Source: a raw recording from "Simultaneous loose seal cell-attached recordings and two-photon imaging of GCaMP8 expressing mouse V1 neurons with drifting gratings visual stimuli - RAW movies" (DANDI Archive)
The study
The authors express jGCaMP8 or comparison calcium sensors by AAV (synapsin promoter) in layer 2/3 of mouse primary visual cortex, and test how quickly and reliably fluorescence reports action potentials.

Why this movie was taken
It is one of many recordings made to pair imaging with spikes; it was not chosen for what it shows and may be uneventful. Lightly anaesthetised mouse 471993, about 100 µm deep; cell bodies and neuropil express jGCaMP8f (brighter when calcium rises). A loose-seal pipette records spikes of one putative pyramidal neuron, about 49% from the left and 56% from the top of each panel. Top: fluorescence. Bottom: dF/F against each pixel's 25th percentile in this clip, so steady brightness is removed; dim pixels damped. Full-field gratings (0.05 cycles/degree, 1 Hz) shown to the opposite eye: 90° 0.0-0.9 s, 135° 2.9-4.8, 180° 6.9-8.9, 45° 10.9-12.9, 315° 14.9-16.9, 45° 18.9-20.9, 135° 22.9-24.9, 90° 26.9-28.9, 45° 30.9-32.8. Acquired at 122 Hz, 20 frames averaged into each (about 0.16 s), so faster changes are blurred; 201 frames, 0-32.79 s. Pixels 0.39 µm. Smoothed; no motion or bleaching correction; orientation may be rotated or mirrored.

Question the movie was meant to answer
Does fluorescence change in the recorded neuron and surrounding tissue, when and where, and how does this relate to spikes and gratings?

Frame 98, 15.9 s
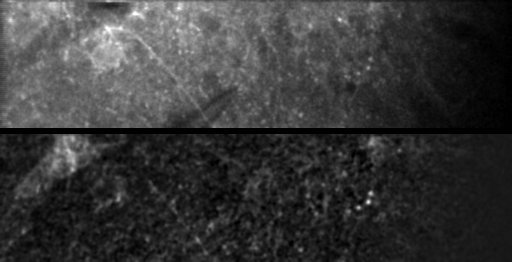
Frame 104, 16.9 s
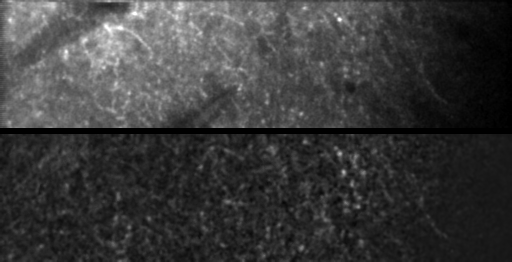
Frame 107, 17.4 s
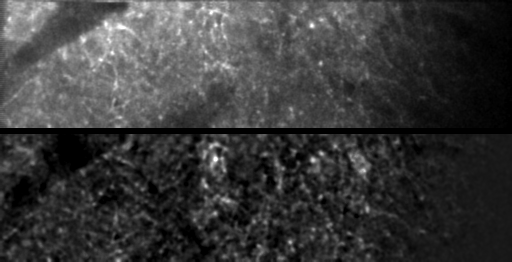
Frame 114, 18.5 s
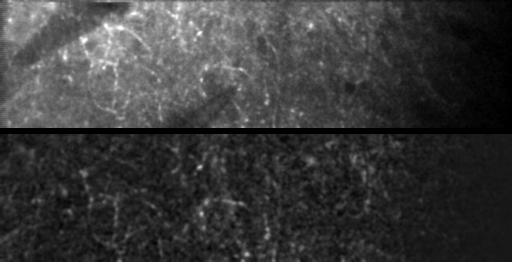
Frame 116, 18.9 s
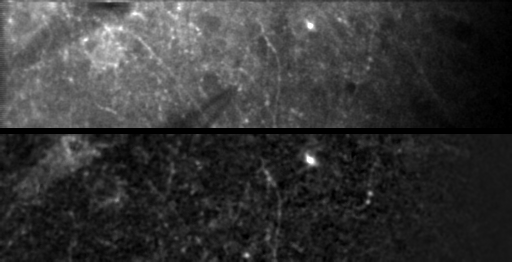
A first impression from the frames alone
One group of far-side puncta may respond to every grating from 315° onward, as a broadly tuned axon would. Seen in frames: puncta in nearly the same place are bright at 15.9 and 16.7 s (315°), 19.7 s (45°), 23.3-23.8 s (135°), 28.0 s (90°) and 31.8 s (45°). They are weak or absent in blanks such as 22.3 and 29.8 s. The notes treated the 315° appearance as displaced anatomy, but recurrence during all five later gratings makes visual drive there plausible too. Established knowledge: many inhibitory interneurons in mouse visual cortex are broadly tuned, whereas many pyramidal cells are sharper. Inference: the puncta may be boutons of a broadly tuned local axon, or of several mixed axons. The earliest cases overlap with tissue movement.

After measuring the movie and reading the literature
Two dots follow gratings; their neighbours do not
In a mouse visual cortex movie, two neighbouring bright dots switch on with gratings of two different orientations (and probably a third) and off between them, but the other dots in the group behave differently, and part of the reported pattern comes from tissue moving through focus.

What cannot be tested comes first: tuning needs repeated trials, and identity needs a stack or a label. Neither exists here. The claim that one group answers every grating fails: 2 of 6 puncta measured follow the gratings, cleanly in 2 of 5 trials.

The dots near the dark oval are real, but the tissue moves through focus from 15.6 s; correlation with the earlier plane falls to about 0.43 near 22 s. Appearances between 15.6 and 25 s may be newly exposed structures, and absence during earlier gratings probably reflects another plane.

After registration the cluster splits. Two dots (B) share fluctuations (residual r 0.91), two neighbours (A) share theirs (0.79), and A-B residuals are 0.04-0.14. B's two dots read 219/106 at 135°, 62/8 in the blank, 193/106 at 90°, 62/4 in the blank and 274/138 at 45°; at 315° they read 112/15.

Focus is the serious rival. The grating epochs lie, on average, at depths between the two blanks, so a focus optimum could mimic off-on-off-on. Frame by frame it fails for 45° and 90°. At 30.9 s the plane barely moves (index 0.99 to 0.92) while B jumps from 58/2 to 288/148. At 28.9 s B drops from 227/114 to 70/6, and at 26.9 s it rises, both with small plane changes. In one depth bin the lower dot averages 272 in gratings and 73 in blanks. A regression on depth and field brightness keeps the grating term for B, not A. The 135° trial lacks such a depth-matched edge, so it is probable only.

Results against the reading: A and B's lower dot are bright in the blank near 22 s; A barely responds at 90°; B shows little at 315°; 1 Hz locking is absent.

The display did not create this. I used the top panel with gamma undone, not the percentile-normalised panel. Averaging 20 frames blurs latency by about 0.16 s and hides whether A's 30.8 s rise precedes the grating. The clip's late window gives few trials.

B is not the recorded cell's spiking output at 135° or 90°: no spikes are listed. Bouton, dendrite and inhibitory identity are inference. The behaviour is ordinary here: 27 of 300 local maxima pass the same contrasts, 23 outside the cluster, and 4 of 5 other movies contain puncta responding at three or more orientations.

The passages read in the source analyse cells only. The nearest opened paper measures orientation selectivity of thalamic boutons in V1 under similar anaesthesia. Broad interneuron tuning and false bouton responses from z-motion are in print. What remains is one small instance of known phenomena.

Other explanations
1. Focus change alone. For: large plane shift from 15.6 s; A1 and B1 bright in the 21-22.8 s blank; ON epochs at depths between the two later blanks. Against for B after 25 s: steps at edges with nearly constant plane, and 272 vs 73 in one depth bin. For B at 90° and 45°: 0.04. For much of the 15.9-24 s pattern and of A and C: 0.6.

2. Several separate, sharper units. For: uncorrelated A, B and C residuals, different timing. For the group: 0.9. Two units hidden within B: 0.1 (residual 0.91).

3. Shared network or neuropil drive. For: field mean 411 in the late blank against 440 in gratings; distant structures have residual correlations of 0.8-0.86 with B; 27/300 puncta pass the same contrasts, 23 of them outside the cluster. Against contamination: local ring subtracted, and the grating term survives the field-mean regressor. Compatible with real drive of B (0.5).

4. Dendritic segment rather than axon. Processes leave B1 up and down-left. Not excluded (0.35-0.4).

5. Coincident spontaneous activity. B: 0.06 (three edges, one unit). A: 0.4; A rises at 30.82 s, within a frame of onset, without a plane change (131 to 249), but only once cleanly.

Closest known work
- PMC8918919 (opened, passages), the nearest. Same: two-photon calcium imaging of single boutons in mouse V1, gratings, light isoflurane with chlorprothixene, per-bouton orientation selectivity. Differs: thalamic (LP/LGN) axons, 12 directions, many boutons. Left as new here: only one instance of an unidentified, probably locally labelled process; no new principle.
- PMC7318612 (opened, passages). V1 boutons change brightness with z-motion, including apparent grating responses; corrected there with an anatomical reference volume. Differs: VIP synaptic sensor, awake mice.
- PMC7618320 (opened, passages). PV+ cells broadly tuned. Differs: somata, known type.
- PMC4460767 (opened, passages). VIP and PV cells weakly selective. Differs: spikes.
- PMC10060165 (opened, passages). The source; somatic tuning only.

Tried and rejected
- First registration failed on a library argument; replaced.
- Cluster as one unit: rejected.
- Whole-movie tuning: rejected because the plane is absent before 15 s.
- Epoch-mean depth argument: insufficient, because ON depths lie between the two blanks; replaced by the edge and matched-bin test.
- Field null by sliding the schedule: 0-7 of 300 pass at ten shifts; a shift of 24 frames, about one stimulus period, gives 29, as expected, so it is not an independent null.
- 1 Hz locking in B: amplitude 0.05-0.24 of the mean with inconsistent phase; no support.
- Tracing B across the field by seed correlation: not decisive.
- Cannot be run: repeated trials per direction, z-stack, axon reconstruction, cell-type label.
- Searches, up to eight hits each, found no paper on this exact preparation.

